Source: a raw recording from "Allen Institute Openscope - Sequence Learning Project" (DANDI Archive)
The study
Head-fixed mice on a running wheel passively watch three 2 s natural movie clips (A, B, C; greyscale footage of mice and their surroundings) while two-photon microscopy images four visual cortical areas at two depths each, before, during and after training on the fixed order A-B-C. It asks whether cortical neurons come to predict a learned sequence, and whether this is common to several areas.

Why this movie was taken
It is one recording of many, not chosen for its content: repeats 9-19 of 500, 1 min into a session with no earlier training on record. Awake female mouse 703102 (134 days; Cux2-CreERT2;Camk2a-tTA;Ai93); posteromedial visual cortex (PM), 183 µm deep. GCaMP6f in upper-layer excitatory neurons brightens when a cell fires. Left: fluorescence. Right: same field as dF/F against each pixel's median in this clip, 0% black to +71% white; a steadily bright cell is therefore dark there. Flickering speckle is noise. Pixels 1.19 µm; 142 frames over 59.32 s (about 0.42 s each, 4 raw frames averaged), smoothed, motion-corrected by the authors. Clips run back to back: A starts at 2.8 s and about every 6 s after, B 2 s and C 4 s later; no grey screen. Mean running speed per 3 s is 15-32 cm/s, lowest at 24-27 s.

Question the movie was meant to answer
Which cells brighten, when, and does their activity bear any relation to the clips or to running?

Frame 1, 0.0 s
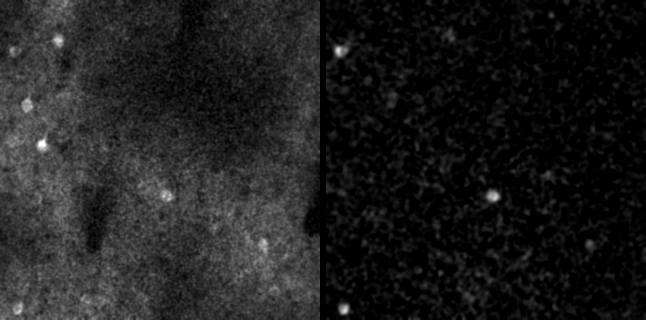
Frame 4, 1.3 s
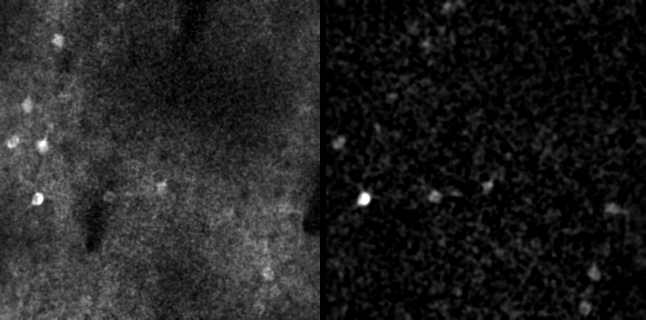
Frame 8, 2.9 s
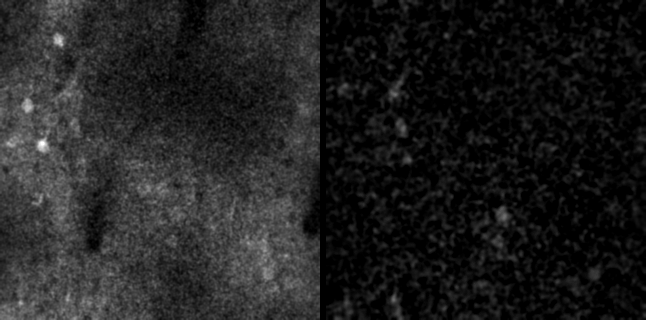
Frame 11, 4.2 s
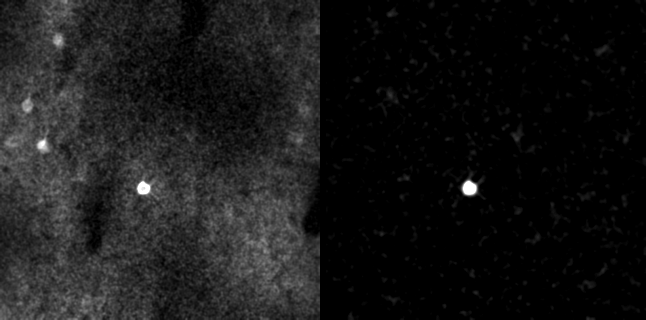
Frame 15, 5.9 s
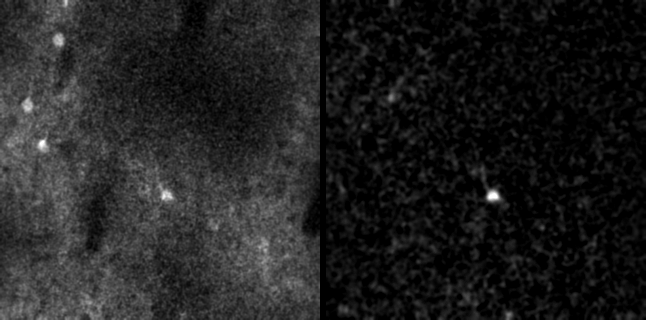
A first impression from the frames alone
The background between cells rises and falls with the clips. In the sampled dF/F frames the background is nearly black from about 0.4 s to 2.0 s into A (3.4, 4.2, 10.1, 16.8, 21.9, 28.6, 33.7, 40.4, 45.4, 52.2, 57.2 s). It is clearly grainier in the first 0.3 s of A (2.9, 15.1, 26.9, 45.0 s), in mid B (5.9, 11.8, 23.6, 30.3, 35.3, 42.1, 53.9, 59.3 s) and in early C (1.3, 13.5, 25.2, 37.0, 55.5 s). From 45.0 to 45.4 s it darkens across the field in one frame. Because zero is black, a small field-wide drop in fluorescence would hide the noise in just this way. The notes treated the speckle only as noise and did not explain this pattern. Two causes are possible: clip-locked neuropil calcium, meaning summed axonal and dendritic activity that falls while a few A cells fire strongly, or stimulus-screen light reaching the detector as clip brightness changes. Either would add a shared clip-locked component to every uncorrected site, so the count of 58 clip-locked sites out of 80 may be inflated for the weaker ones. It cannot explain the bright somata, which stand out locally.

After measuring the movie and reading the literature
Screen light probably leaks into brain recording
The whole picture, including the inside of blood vessels, brightens and dims by a few per cent in step with the film clips the mouse watches, probably because screen light reaches the microscope's detector on top of a slower signal from brain tissue.

Between the firing cells of this patch of posteromedial visual cortex, the whole field breathes with the film. The first reader saw it as changing graininess. In raw units it is a real change of -3.5 to +4.2%, with 76% of its variance explained by position in the A-B-C cycle. It recurs in 4 of 5 other movies, not in the LM movie.

The cause is not directly tested: clip luminance and a no-fluorescence control were unavailable. Three measurements point to screen light.

First, place. Blood-vessel lumens hold no labelled neurons. My first vessel mask was mostly dim tissue; on true lumens, clip-locked change is 0.72-1.01 as large as in nearby tissue, while unlocked, presumably neural, change is only 0.36-0.40 as large, in 3 of 3 movies of this mouse. Dim-versus-bright tissue agrees in 5 of 6 movies, weakly in 15134.

Second, grey screens. In one random-order movie, lumens fluctuate half as much during grey as during clips. The other grey movie lacks a clear effect to test.

Third, speed. In the main movie the lumens peak 0.2 s into A and have fallen by 0.6 s, when or before 8 of 9 A-onset sites peak. Steps from B to C show no resolvable delay in two movies; two others were too noisy, and the main C-to-A step fits slightly before nominal onset, so absolute timing is loose. The other movies show the early A transient only weakly.

Light is not everything. No locked map is flat, and a part scaling with tissue brightness also locks, clearly in 2 of 6 movies. Both of the reader's candidates are thus likely.

Could processing create it? Averaging four frames and 0.9 px smoothing cannot generate a 6 s rhythm, though they blur timing and carry a little tissue signal into vessel edges (the lumen mask was eroded). The dF/F panel's cut at zero creates the graininess, not the underlying change. Clipping at black affects 13-19% of lumen samples and makes lumen amplitude an underestimate. One minute per session is a small excerpt.

Practical consequence, main movie: 77 of 80 patches away from active cells test as clip-locked uncorrected, 4 of 80 after subtracting the surround. Detected sites go from 68 to 44 of 80; bright ones mostly survive (20 of 27), weak ones mostly do not (7 of 26). Surround subtraction can also remove true signal.

Stimulus light in two-photon images and stimulus-driven neuropil are both known. What remains is a warning about these recordings, not a biological finding.

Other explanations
Neuropil calcium alone (about 10%): present, and in the main movie the brightness-scaled part locks (eta2 0.53, shuffled maximum 0.33). Against it as sole cause: lumen gain twice that of spontaneous change, quiet lumens in grey, speed. In 15134 the maps differ least, so neuropil may dominate there.
Out-of-focus superficial fluorescence or cross-talk from a simultaneously imaged plane (about 8%): could fill vessels evenly. Against: it should also fluctuate in grey and lag like GCaMP. Not directly tested.
Haemodynamics, motion, laser or gain changes (about 2%): in-plane shift is tiny; z motion was not measured; gain would scale strictly with brightness; sub-second steps are fast for blood.
Display or processing only (excluded for the movement itself, since raw means move): see full report.
Row-locked flicker was sought and not found (left/right row coherence -0.014 to 0.003, six movies). This counts weakly against light flicker; four-frame averaging would hide it and there was no positive control.

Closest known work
Nearest: PMC9041195 (opened at passages): stimulation light can interfere with two-photon detection and cause light artefacts; gives a time-interleaved LED fix. Same kind of artefact; differs in display and organisms (fish, fly larva).
PMC10089923 (opened at passages): gates arena light to line ends to protect a head-mounted three-photon microscope; problem prevented, not measured in a film experiment.
PMC5519560 (opened at passages; abstract): mouse V1 neuropil is strongly stimulus-driven, more reliable than neighbouring somata and coherent over distance; lumen/neuropil ratio about 0.6. Same as our slower part; used gratings; no uniform light term in the passages read.
PMC10192216 (opened at passages): another OpenScope two-photon dataset, neuropil-subtracted; no stray light found.
PMC10335829 (opened at passages): Allen data sharing; neuropil traces supplied; no stray light found.
PMC10849505 (search result only): sequence learning in V1, different stimuli.
Left as new: only the specific warning, with numbers, for these recordings.

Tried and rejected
First vessel mask: mostly a dim patch, replaced; a check's 'deep vessel' lines share the fault and are not used. Raw amplitude against brightness alone looked proportional and could not decide. Circular-shift nulls were inflated by the 6 s periodicity. First time base replaced. Pooled edge fits hid movies where timing was unresolved; per-movie fits in a check. The lag of the scaled behind the uniform part (main r 0.42 at +3 frames; others 0.15-0.31 at +2 or +3) is partly built in, because one is subtracted to get the other, and used the old time base; not used as evidence. Lower cross-mouse similarity of the scaled part (0.33-0.58) may just reflect its noise. Removing only the uniform part leaves 38 of 80 inactive patches locked: residual neuropil or imperfect removal. The first reader's 58 of 80 was not reproduced; my sites and test differ.

